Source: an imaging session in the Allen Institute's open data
# Motor cortex keeps following a task while its controlling neuron idles

One neuron in this mouse's motor cortex was supposed to earn its water. The cell burst vigorously for about two minutes, mostly at the wrong time, and then fell back to its low resting rate. The water kept coming, because the cell's resting glow, helped by measurement noise, was enough to drive the apparatus. Near the end of the half hour the mouse largely stopped drinking, while the spout went on arriving.

These accidents show what cells in the upper layers of motor cortex did when reward needed no neural effort, and then when it was no longer taken. Some cells answered the start tone within about 40 ms whether or not the mouse went on to drink. Two cells added a much larger, later answer during the middle of the session, when the spout was slow and the mouse was still drinking. Other cells marked the first lick, or the seconds after water, and lost those responses when the offer was ignored.

## The circuit and the task

Layer 2/3 of motor cortex combines input from the thalamus and other cortical areas, and passes it to the deeper neurons that command movement. Its cells can be conditioned one at a time. In a preprint on this task, Daie and colleagues (2026) report that the chosen cell's response roughly doubles within 40 trials, that most neighbours change little, and that brief bursts deliver most of the spout's travel in the last second before reward.

Here 27 hand-picked cells were imaged 150 µm deep in the primary motor cortex of a five-month-old female, at 58 frames per second. Her genetic driver targets excitatory neurons, but the records do not name the calcium indicator, so the cell type is likely rather than certain. Responses are given as percentage changes in brightness, an indirect measure of firing that includes light from surrounding fibres.

A tone began each trial. The brightness of one cell, the conditioned neuron, then set the speed of a spout that had 10 s to travel 7 mm to the mouth. A lick within 2 s of arrival released water. After a 3 s pause, the conditioned neuron had to stay dim for 0.2 s before the spout withdrew. The next tone followed about 0.75 s later, so the withdrawal foretold it. The session held 154 complete trials in 31 minutes. The mouse licked ahead of the water from the first trial, so she probably knew the routine already.

## The conditioned neuron burst between trials, then returned to rest

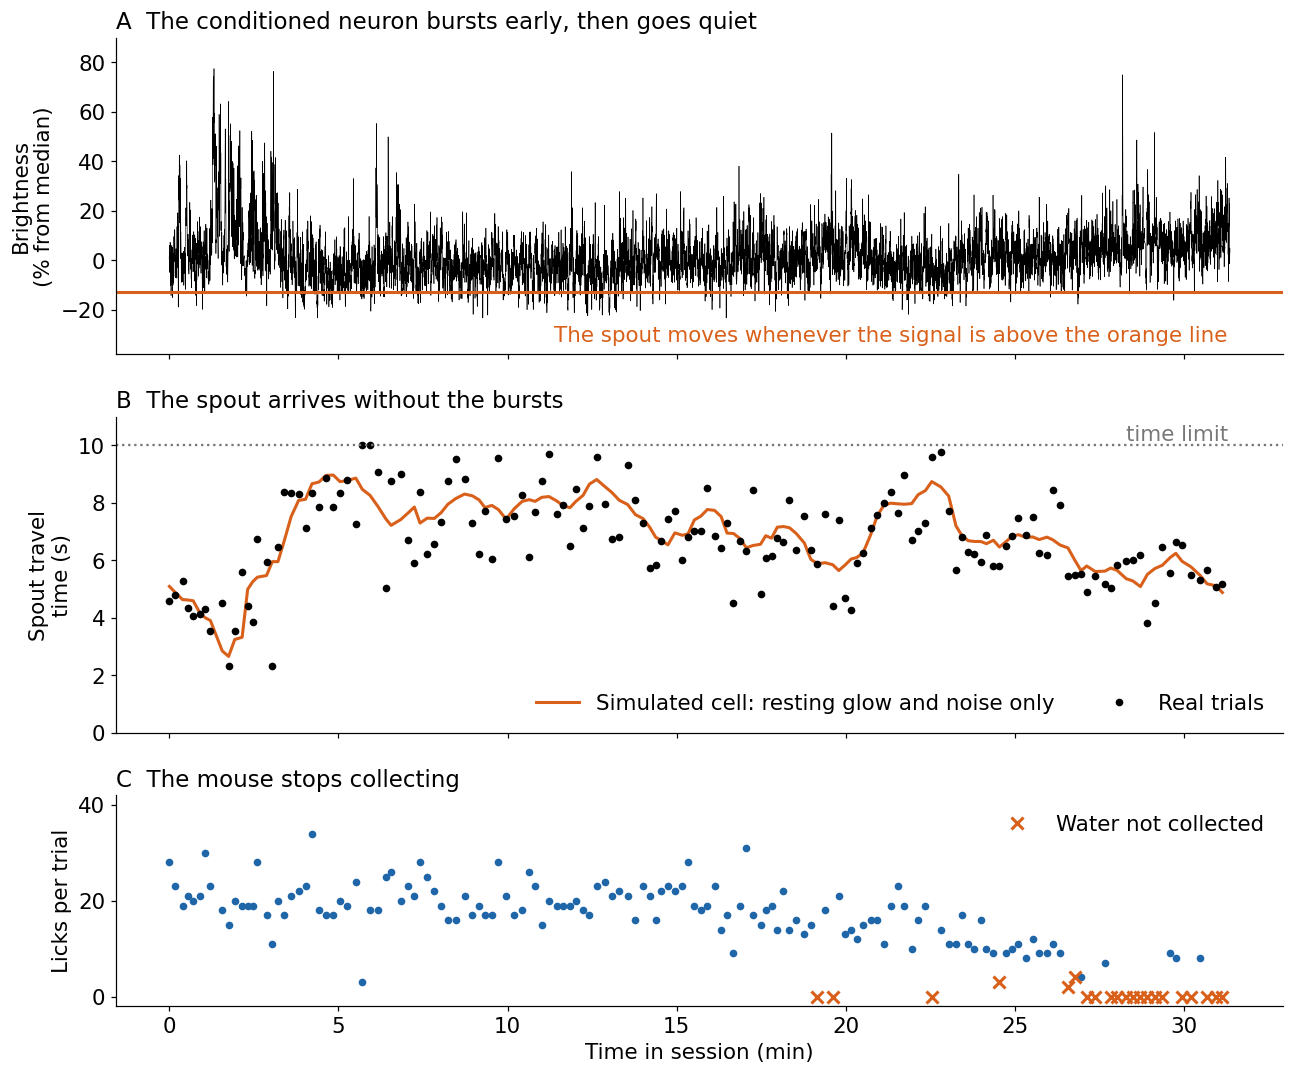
At rest before the task, the conditioned neuron produced about 4 bursts a minute, counting brightenings that stood well clear of the noise. In trials 8 to 18 it produced 21 a minute. Over the remaining 136 trials it produced about 3. The field as a whole did not fade: when this cell's fluctuations nearly halved, those of most neighbours held steady or grew.

The early bursts were badly timed. Of 52 in the first 18 trials, 44 fell in the 60% of the time outside the spout's approach, where they earned nothing and could only delay the next trial. The extra wait for the cell to dim averaged 2.9 s in those trials and once reached 13.6 s. Afterwards it averaged 1.1 s, although by then the rig also accepted a brighter cell as dim. Part of the imbalance is built in, because bursts shorten approaches and lengthen pauses. In equal 3 s windows the cell burst two to three times as often after water as after the tone, but the tone was itself withheld until the cell had dimmed.

Daie and colleagues also saw activity after reward lengthen the pauses as mice learned, so this may have been the start of learning. If so, it did not last. It ended about six trials after the experimenter cut the spout's gain by 31%, around trial 12. Since the cell only returned to about its resting rate, there is no sign that it was trained into silence. A passing bout of excitability, or of some early movement, would fit a single episode like this equally well.

## Its resting glow earned the water

The spout arrived on 152 of 154 trials, which looks like mastery. But the threshold for moving it lay 13% below the cell's median brightness, whereas the published protocol puts it at the resting median. A simulated cell with no bursts, only the real cell's slowly changing resting level and measurement noise, completed virtually every trial from the 19th onward, in a median of 7.3 s against the real 6.9 s. The noise helped, because upward flickers sped the spout and downward ones could not reverse it. The glow alone would have taken about 10 s, right at the time limit.

The real cell added little. Removing its bursts would have lengthened those trials by about 0.2 s on average. Its activity moved the spout no faster after real tones than after randomly chosen moments (7.0 against 7.1 s). The last second of the approach covered 13% of the distance, as expected from a steady crawl.

Travel time did shorten, from 8.3 s in trials 19 to 50 to 5.5 s in the last 20. This resembles a learning curve, but nearly all of the improvement remained with the bursts removed, and the fast final trials were mostly ones the mouse ignored. The cell's resting brightness had crept up by about 10%, and that slow level tracked travel time closely (rank correlation −0.67). The image drifted about 10 µm sideways over the session, so optical drift is the likeliest cause, although a rise in steady firing cannot be excluded. For most of the session, then, the circuit faced a tone followed by a slowly approaching reward that it hardly influenced.

## The tone recruits cells over a tenth of a second

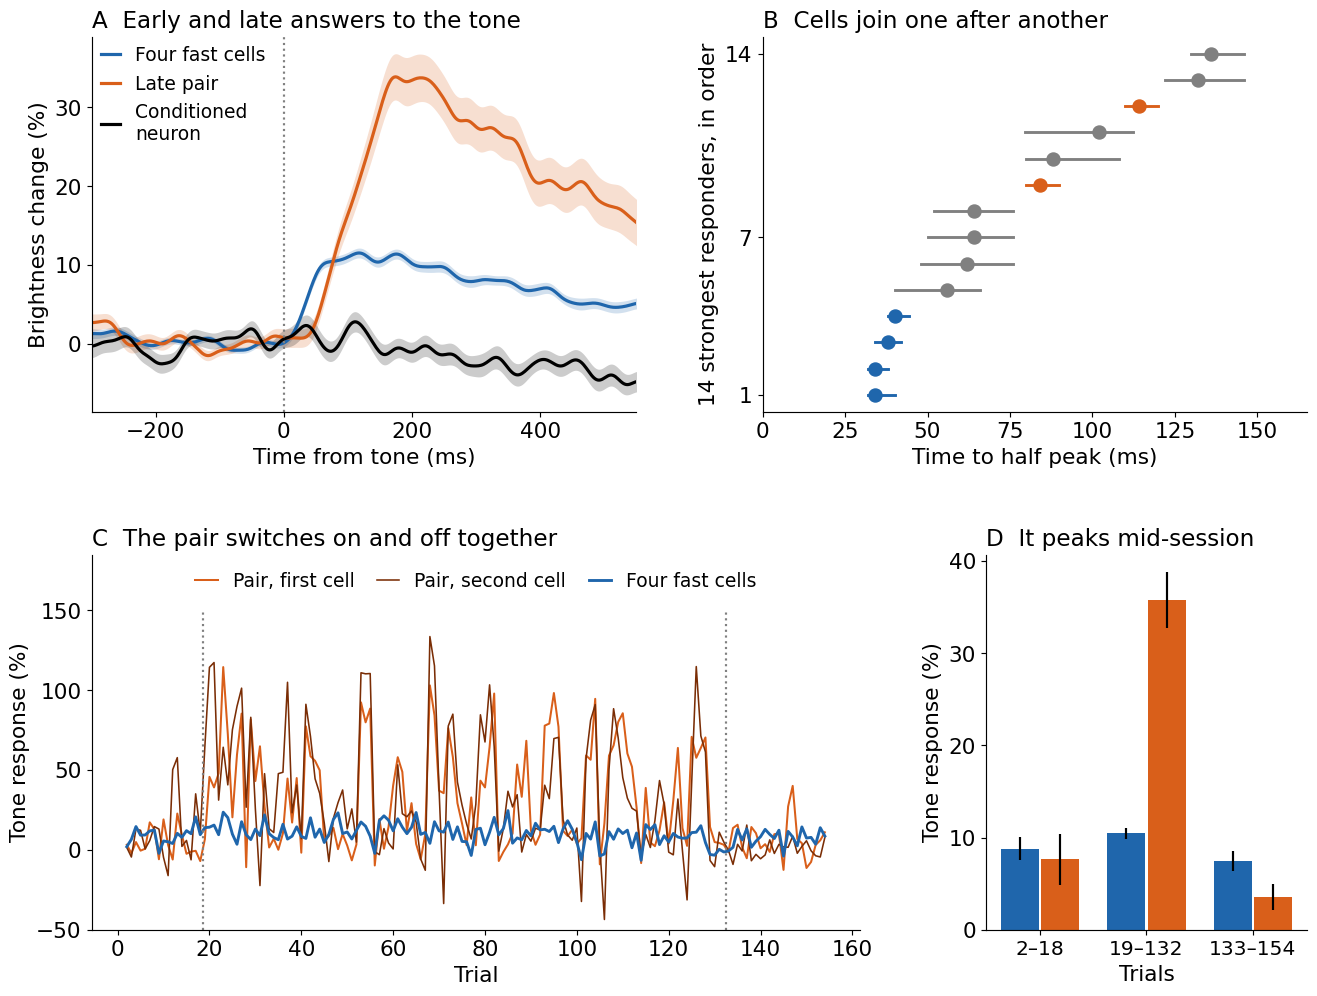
The tone brightened 25 of the 27 cells beyond what shifted timings produced. The median response was 5.5%. The conditioned neuron was one of the two exceptions, which may reflect how such cells are chosen: the published protocol prefers cells with weak responses at trial start.

The population signal began rising about 30 ms after the tone. Of the 14 strongest responders, four fast cells reached half their peak by about 40 ms, four more at about 60 ms, and six late cells between 85 and 140 ms. The order repeated between odd and even trials (rank correlation 0.70 among the 19 clearest responders). Absolute times could be off by about 30 ms, but that would shift all the cells together.

The pattern across cells did not resemble the tissue-movement pattern described below (correlation 0.18). The fast cells followed the tone rather than the spout's motor, since their timing barely changed when the spout started 50 ms later. No lick touched the spout in the half second after a tone, but it was then out of reach, so tongue or body movements could have gone unrecorded. The smallest responses may belong to surrounding fibres rather than to the cells themselves.

The earliest responses are fast enough to come from below the cortex. Inagaki and colleagues (2022) showed that an auditory go cue travels from the midbrain through the thalamus and reaches frontal motor cortex in about 25 ms. A similar route is plausible here. The later responses could reflect spread within cortex, or a movement that the tone sets off.

## Two cells answer strongly in the middle of the session

The two largest tone responses belonged to a pair of late cells, with half-rise times of about 85 and 115 ms. In the first 18 trials, when the spout took about 4 s, they responded by only 8%. In trials 19 to 132, when it took about 7 s and the mouse was still drinking, they averaged 35%. In the last 22 trials, when she declined most offers, they fell to 4%. The other four late cells faded then too, from 10% to 2%. Across the same three stages the four fast cells gave 9%, 11% and 8%. The tone kept reaching the cortex, and what changed most was how strongly the late cells took it up.

Even in the middle stage the pair was episodic. Its response exceeded 40% on 44 of 114 trials, typically in runs of a few, and only just reached that level on one of the 39 trials outside that stage. The two cells rose and fell together from trial to trial (correlation 0.66). They are not one cell seen twice: their frame-to-frame noise was independent, and during rest before the task they were barely correlated (0.14).

The pair also flared during the approach itself. In the middle stage it was strongly active for 11% of approach time, against 4% of the seconds after water. Six other cells tended to be active on the same trials (correlations 0.45 to 0.56), which suggests a larger ensemble. The conditioned neuron was not a member (0.00), and the flares did nothing for the spout (0.04 with travel time). They were also unrelated to anticipatory licking and to measured image movement.

My guess is that this ensemble reflects bouts of effort, perhaps a limb or postural movement that the mouse tried once water became slow and dropped when she lost interest. If so, the effort never reached the one cell that mattered. But waiting was not required: the pair flared during the very first approach, and a long wait only weakly predicted a large response to the next tone (0.17, p = 0.08). And the stages were defined after the fact and each occurred once, so effort cannot be separated from arousal or the passage of time.

## Lick-related cells need the act, not just the offer

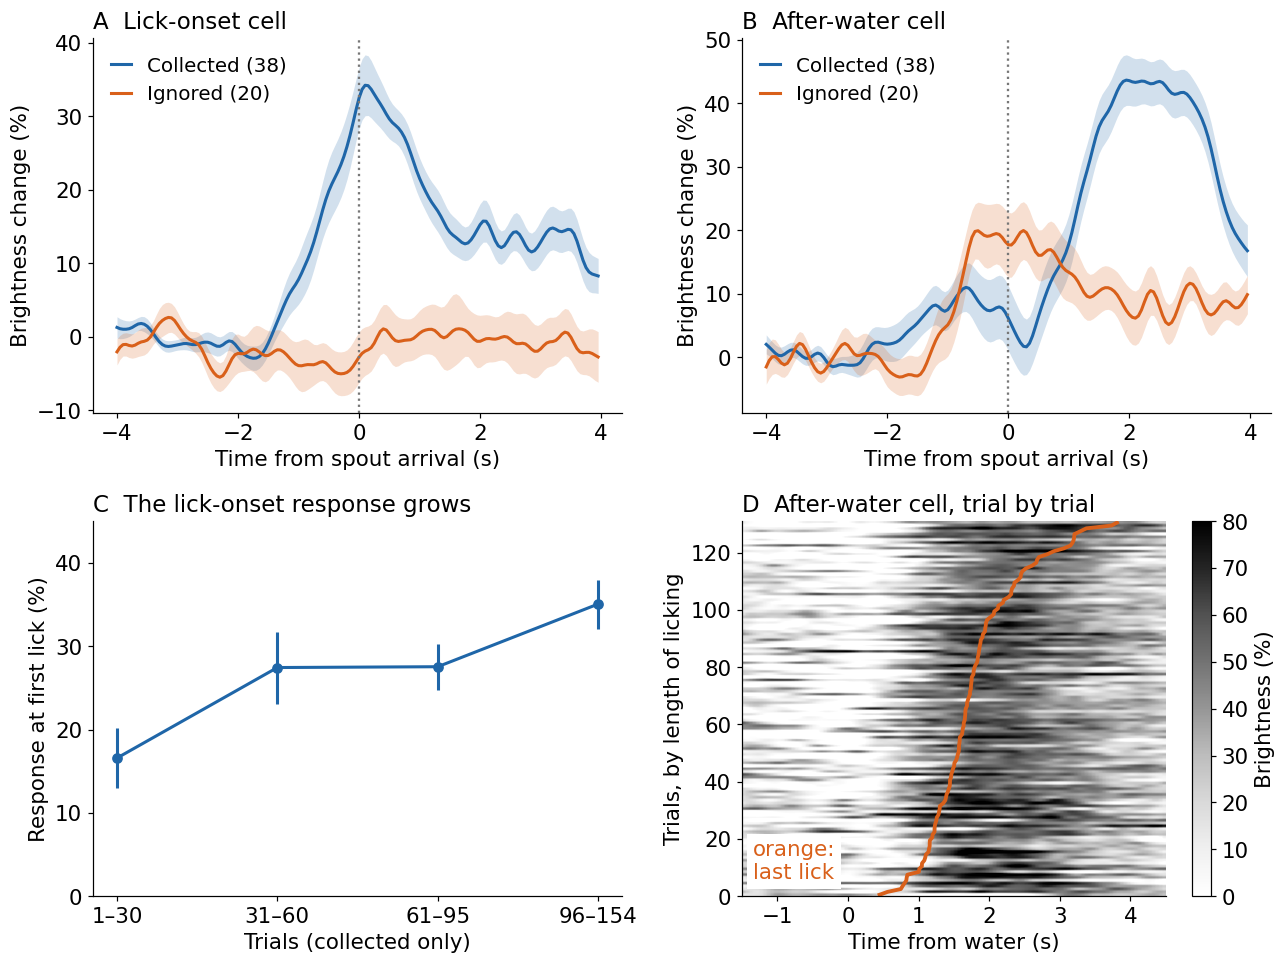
The mouse left 21 offers uncollected, including 17 of the last 22, probably because she was sated. On 20 of them she made no lick in the 2 s before or after arrival. She collected 38 others from trial 96 onward, mostly earlier than the ignored ones and after slightly slower approaches. Allowing for time in the session, about a third of the cells distinguished the two kinds: 9 of 27 at arrival, and 10 about two seconds later.

The clearest at arrival was a lick-onset cell. It brightened by 29% when the mouse collected and changed by −3% when she did not. It reached half its peak about 0.1 s before the tongue first touched the spout and peaked 0.15 s after. Other lick-related cells formed a short sequence around it, the earliest reaching half height about 0.2 s before contact and the latest peaking 0.8 s after. The sensor registers only contact, so an early rise may accompany licks that fell short.

The lick-onset cell's response doubled over the session, from 17% in the first 30 trials to 35% in the last stretch, while its typical brightness stayed about the same. Of six other lick-related cells, one also grew and one held steady. The other four weakened by about 30 to 60% in the last stretch, as licking fell from 21 to 13 licks per collected trial. The lick-onset cell therefore does not simply count licks. It may help to start a bout, or receive the mouth and posture signals that accompany the start. Whether its growth reflects plasticity or a changed way of reaching for the spout is unknown.

## One cell answers water a second late

The most predictable cell in the field was near its minimum when water arrived. It then climbed, reaching half height after 0.95 s and peaking after a little more than 2 s. It rose on 129 of 131 rewarded trials. In the late trials it brightened by 42% after collected offers and by 8% after ignored ones. On ignored trials it instead rose by about 18% as the spout came close, more than half of which matched the tissue movement described below.

A cell this slow might be signalling the end of licking, but its timing says otherwise. When licking stopped 1.2, 1.7 or 2.4 s after the water, the cell reached half height at 0.95, 0.90 and 1.00 s. Its amplitude was unrelated to the length of the bout. The start of licking did matter. When the first lick came 0.25, 1.0 or 1.7 s before the water, half height came 1.2, 0.9 and 0.7 s after the water. The response did not weaken as the mouse drank her fill: it was 33% early in the session and 42% late.

Reward-related activity is known in motor cortex, although in a conditioning study by Lee and colleagues (2022) the reward responses of pyramidal neurons habituated over a week of training. This cell showed no such decline within half an hour. Its steady size, and its earlier rise after a head start in licking, suggest a stage in the act of drinking, such as swallowing or sensation in the mouth, more than a report of the water's value. It may not be specific to water. On the only two timed-out trials, when the mouse licked but received nothing, it still rose by about 24%.

## Apparent spout-position cells are probably moving tissue

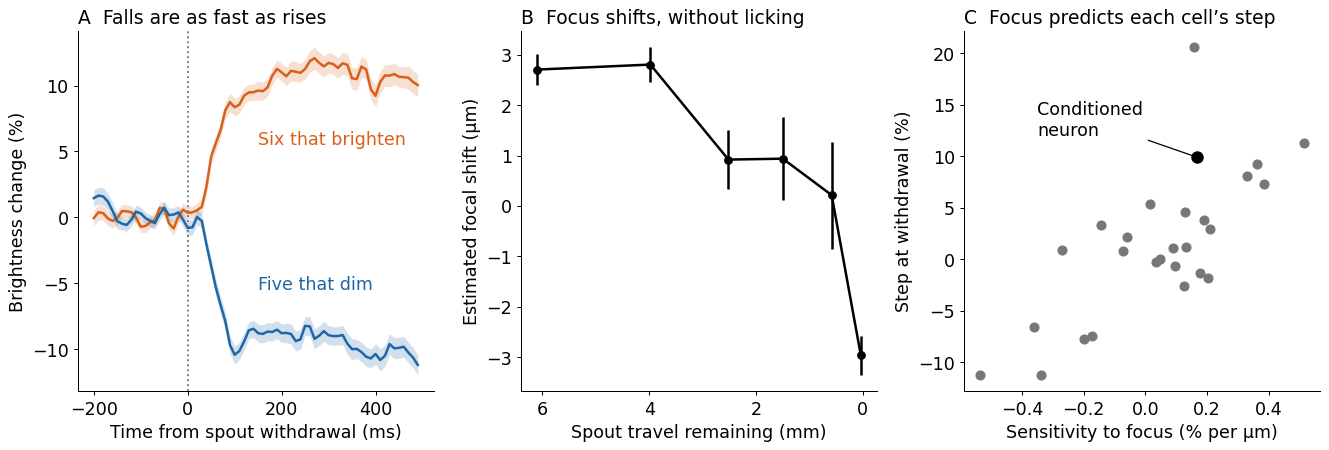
Many cells seemed to know where the spout was. When it withdrew, 12 cells stepped up in brightness and 7 stepped down, by amounts ranging from −11% to +21%. The same pattern appeared on ignored trials (correlation 0.90), and on those trials it ran in reverse when the spout arrived (−0.82). It would be tempting to call these near cells and far cells.

Their speed argues against that. The five cells that dimmed most completed nearly the whole fall between 40 and 90 ms after withdrawal, by which time the spout had moved about a millimetre. Tone responses in this field took 210 to 470 ms just to decay by half. A halt in firing should not dim a cell so abruptly.

The microscope's estimate of focal depth also differed by about 6 µm between far and near spout positions, even without licking. Each cell's sensitivity to focus, measured while the spout was distant, predicted the direction and relative size of its step (correlation 0.73). Depth movement is a known source of false signals in awake imaging (Ryan and colleagues, 2020). Probably the spout pressed on the mouth, or the mouse held her jaw differently when it was close, and the brain shifted slightly.

The case is not complete. The measured sensitivities account for at most a quarter of the steps' size, and sensitivities measured at rest predicted them poorly. The depth estimate is noisy and comes from the same images as the cells. Some true touch response may be mixed in. The conditioned neuron was affected too, dimming by 4% as the spout arrived, so the spout's position probably fed back on the signal that drove it. Its 10% step at withdrawal overstates the effect, because the spout withdrew only when this cell was dim.

The lick-onset and after-water responses survived removal of this pattern. Collected and ignored trials then gave 31% against 1% for the first cell, and 36% against −2% for the second. Focal depth differed between those trial types by no more than 2 µm.

## What the circuit was doing

Most cells were only loosely tied to the task. Tone, spout, licks and water together predicted a median of 8% of a cell's fluctuations on held-out trials, and 42% for the after-water cell. Those figures, for brightness averaged over 0.2 s, include the movement signal. Six cells fell below 5%, the conditioned neuron among them. Measurement noise made up only about a fifth of a typical cell's fluctuations. Some of the rest was shared between cells: pairs that varied together at rest largely did so during the task as well (correlation 0.75 across pairs).

In this one mouse, neighbouring cells carried signals that changed over the session to very different degrees. The early tone response persisted after she lost interest. The late response came and went with the stage of the session. The lick-onset and after-water cells stayed strong on the occasions when she drank, while several other lick-related cells faded as her bouts shortened. None of this built up the conditioned neuron, and a likely reason is that nothing required it to. When a quiet cell earns water on almost every trial, reward says little about which cell to change.

